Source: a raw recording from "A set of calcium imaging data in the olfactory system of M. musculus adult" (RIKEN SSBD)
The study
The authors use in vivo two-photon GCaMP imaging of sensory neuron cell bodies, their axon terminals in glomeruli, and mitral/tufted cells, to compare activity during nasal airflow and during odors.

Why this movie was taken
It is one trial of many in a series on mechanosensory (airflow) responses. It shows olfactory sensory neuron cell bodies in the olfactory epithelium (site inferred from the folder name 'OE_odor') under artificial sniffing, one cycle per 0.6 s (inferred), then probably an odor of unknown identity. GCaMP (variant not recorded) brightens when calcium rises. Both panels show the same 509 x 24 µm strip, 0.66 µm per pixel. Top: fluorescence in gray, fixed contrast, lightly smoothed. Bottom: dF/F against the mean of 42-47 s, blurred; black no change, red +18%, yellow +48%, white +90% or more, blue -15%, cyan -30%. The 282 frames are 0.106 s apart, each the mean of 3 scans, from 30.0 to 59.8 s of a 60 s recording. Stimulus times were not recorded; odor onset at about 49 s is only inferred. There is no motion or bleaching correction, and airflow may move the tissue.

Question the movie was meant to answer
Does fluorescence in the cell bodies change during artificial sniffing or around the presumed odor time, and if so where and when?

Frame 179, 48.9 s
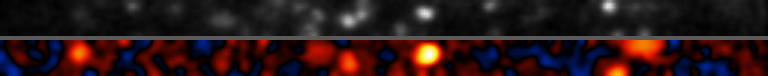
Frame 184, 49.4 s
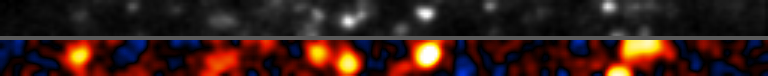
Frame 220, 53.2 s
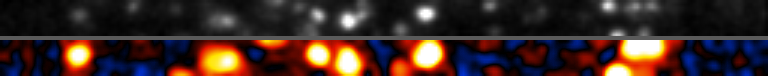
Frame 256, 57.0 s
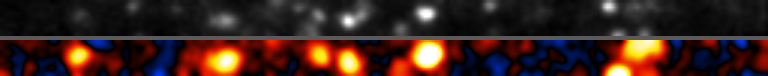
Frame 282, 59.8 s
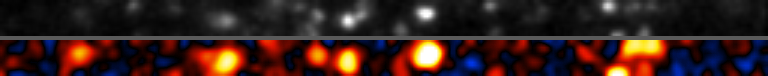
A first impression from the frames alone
Recruitment time and persistence are dissociated: one of the latest, slowest neurons hardly declines. Frames: the stronger part of the broad site is only weakly raised at 49.4-49.5 s, reaches its plateau near 52-53 s and is still strongly raised at 59.8 s. The strongest soma starts first and also stays high. The dim soma beside the pair starts early but falls from the display limit at 53.2 s to roughly +35% at the end. If affinity alone ranked the cells, late low-affinity cells should fall first when odor wanes. Known: calcium feedback on CNG channels and slow calcium clearance shape OSN responses. Inference: these neurons may differ in adaptation, in odor off-rate or deactivation, in calcium extrusion, or in indicator level and buffering. The late cell could also integrate a slowly accumulating odorant component.

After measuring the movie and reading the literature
Smell neurons differ in how long calcium lasts
In four of four trials of one patch of nasal tissue, one of ten measured smell-neuron sites rose last yet kept over 90% of its calcium signal to the end, while another late riser lost about two-thirds; the cause is untested, and diverse, repeatable responses of this kind are already described.

What cannot be tested comes first. Odor identity, onset, duration and concentration are unrecorded, so neither affinity nor the mechanism of persistence was tested. All evidence is from one field, four trials and ten sites.

Within that limit the core observation holds. In 4 of 4 trials, 1 of 10 sites, the stronger part of the broad site (W), is both the last to reach half of its rise and the highest at the end (mean 50.30 s and 94% of peak). The strongest soma (S) rises early and keeps 84%. The dim soma beside the pair (D) keeps 33%, the lowest in 4 of 4.

Part of the observation was wrong. D does not start early; its half-rise is second latest in 3 of 4 trials and fourth in one. D also has the steepest late slope in only 2 of 4, and S's first place by half-rise depends on which rim of the clipped soma is measured. W against D is therefore the useful contrast.

Could processing make this? Averaging three scans and light blur act over about 0.1 s and a few micrometers, and cannot hold a signal up for 8 s in one cell. The clip centre of S and the pair is lost; W and D do not clip. Non-responders drift by -5 to +9%, and correcting for this leaves W at 0.89-0.97. The excerpt stops at 59.8 s, so W's decay time is only bounded, above about 50 s. W could still contain two cells.

'Dissociated' is only partly right. A cell without leak reaches half of its own maximum later. With equal onset and drive, that alone predicts a W-D lag of 0.32 s; 0.34-0.63 s is observed. So persistence explains about two-thirds of the lag in this model, and less if neighbour spill is removed. S, early and persistent, is the clearer sign that onset and persistence are not locked. Among ten sites no correlation was detected, a weak test.

Static indicator saturation fails for W and may flatten S. Slow clearance, continued drive and calcium buffering remain open.

The nearest paper opened, PMC7335155, already states that OSN somata in one field have highly diverse calcium kinetics and trial-stable waveforms. Extrusion studies show how termination can be slowed (PMC2621343; PMC8092659). What is left is one nearly non-decaying site set beside a similarly late, fast-decaying one: a repeatable case of a known kind. The source paper could not be checked.

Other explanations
1. Continued drive on W and S (slow receptor off-rate, residual odor, slowly accumulating component): not excluded, about 35% as a contributor. For: W creeps up after 52 s and has a small lag that slow decay does not explain. Against: shared residual odor would have to spare neighbours. Sniff-rate modulation cannot decide: non-responding and edge cells show it before odor, as motion would give.
2. Indicator saturation: excluded as sole cause for W; a static function of the typical cell fits badly (rms 0.16), and at matched reference level W is 0.37 rising but 0.94 falling. Possible part for S (rms 0.06), about 35%. D also fits at rms 0.06.
3. Focus drift, motion or background: under 5% as the cause. Late control changes reach +9%, but corrected W stays at 0.89-0.97.
4. Indicator level or buffering: about 25% as a main cause, untested. Resting brightness does not sort it: W and D are similar and end oppositely.
5. Immature or other cell type with slow calcium removal: about 10%, untested.
6. Two cells within W: not excluded. Kinetics grade across the broad site, though W stays at 0.90-0.99 after subtracting scaled neighbour signal.
7. Affinity alone sets order: not tested; the traces only show that half-rise does not predict persistence among these 10 sites.

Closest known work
Nearest, PMC7335155 (opened), Zak et al. 2020: in vivo two-photon imaging of OSN somata in mouse epithelium, OMP-GCaMP3. It states that calcium response kinetics across OSNs in a field are highly diverse and that each cell's waveform is remarkably stable across trials of the same odor when respiration is stabilized (its Supplementary Fig. 1, not available here). Same: preparation, diversity, trial-to-trial stability. Left as new, only as far as the passages read: onset set against decay in named cells, and one site with almost no decay for 8 s.
PMC2621343 (opened): mouse OSN knobs clear IBMX-evoked calcium with tau 8.5 s, 21.3 s without OMP, and 35.1 s against 11.0 s with the NCX blocker DCB. Same: the ordinary 6-11 s scale, and slow clearance as a possible route. Differs: intact epithelium ex vivo, knobs, manipulated clearance; W's apparent tau (above about 50 s) exceeds these means.
PMC8092659 (opened): states that NCKX4 loss greatly prolongs odor responses with onset little affected, citing earlier work, so the two are separable. Differs: knockout, behavior.
PMC6597857 (opened): latency, rise and duration measured separately for OSN terminals after single inhalations. Differs: axon terminals, single-inhalation scale.
PMC8085013 and PMC9352350 (opened): nothing closer in the passages read.
PMC8059884 (not opened; abstract): diverse dynamics of glutamatergic input to mitral/tufted cells.

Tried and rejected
Sniff-locked modulation as a sign of continued drive: uninformative, since non-responding and edge cells show it too. Static saturation of a common time course: rejected for W, possible in part for S. Neighbour spill: does not remove W's persistence. Background, ROI size, gamma: no effect on W or D. Drift: present up to +9% in controls, too small. D as an early starter: rejected. D as simply the steepest faller: withdrawn, 2 of 4 trials. Slow decay as the full account of W's lag: withdrawn, about two-thirds in the model. Infinite W decay time: narrowed to above about 50 s. A last literature search was refused at the limit.

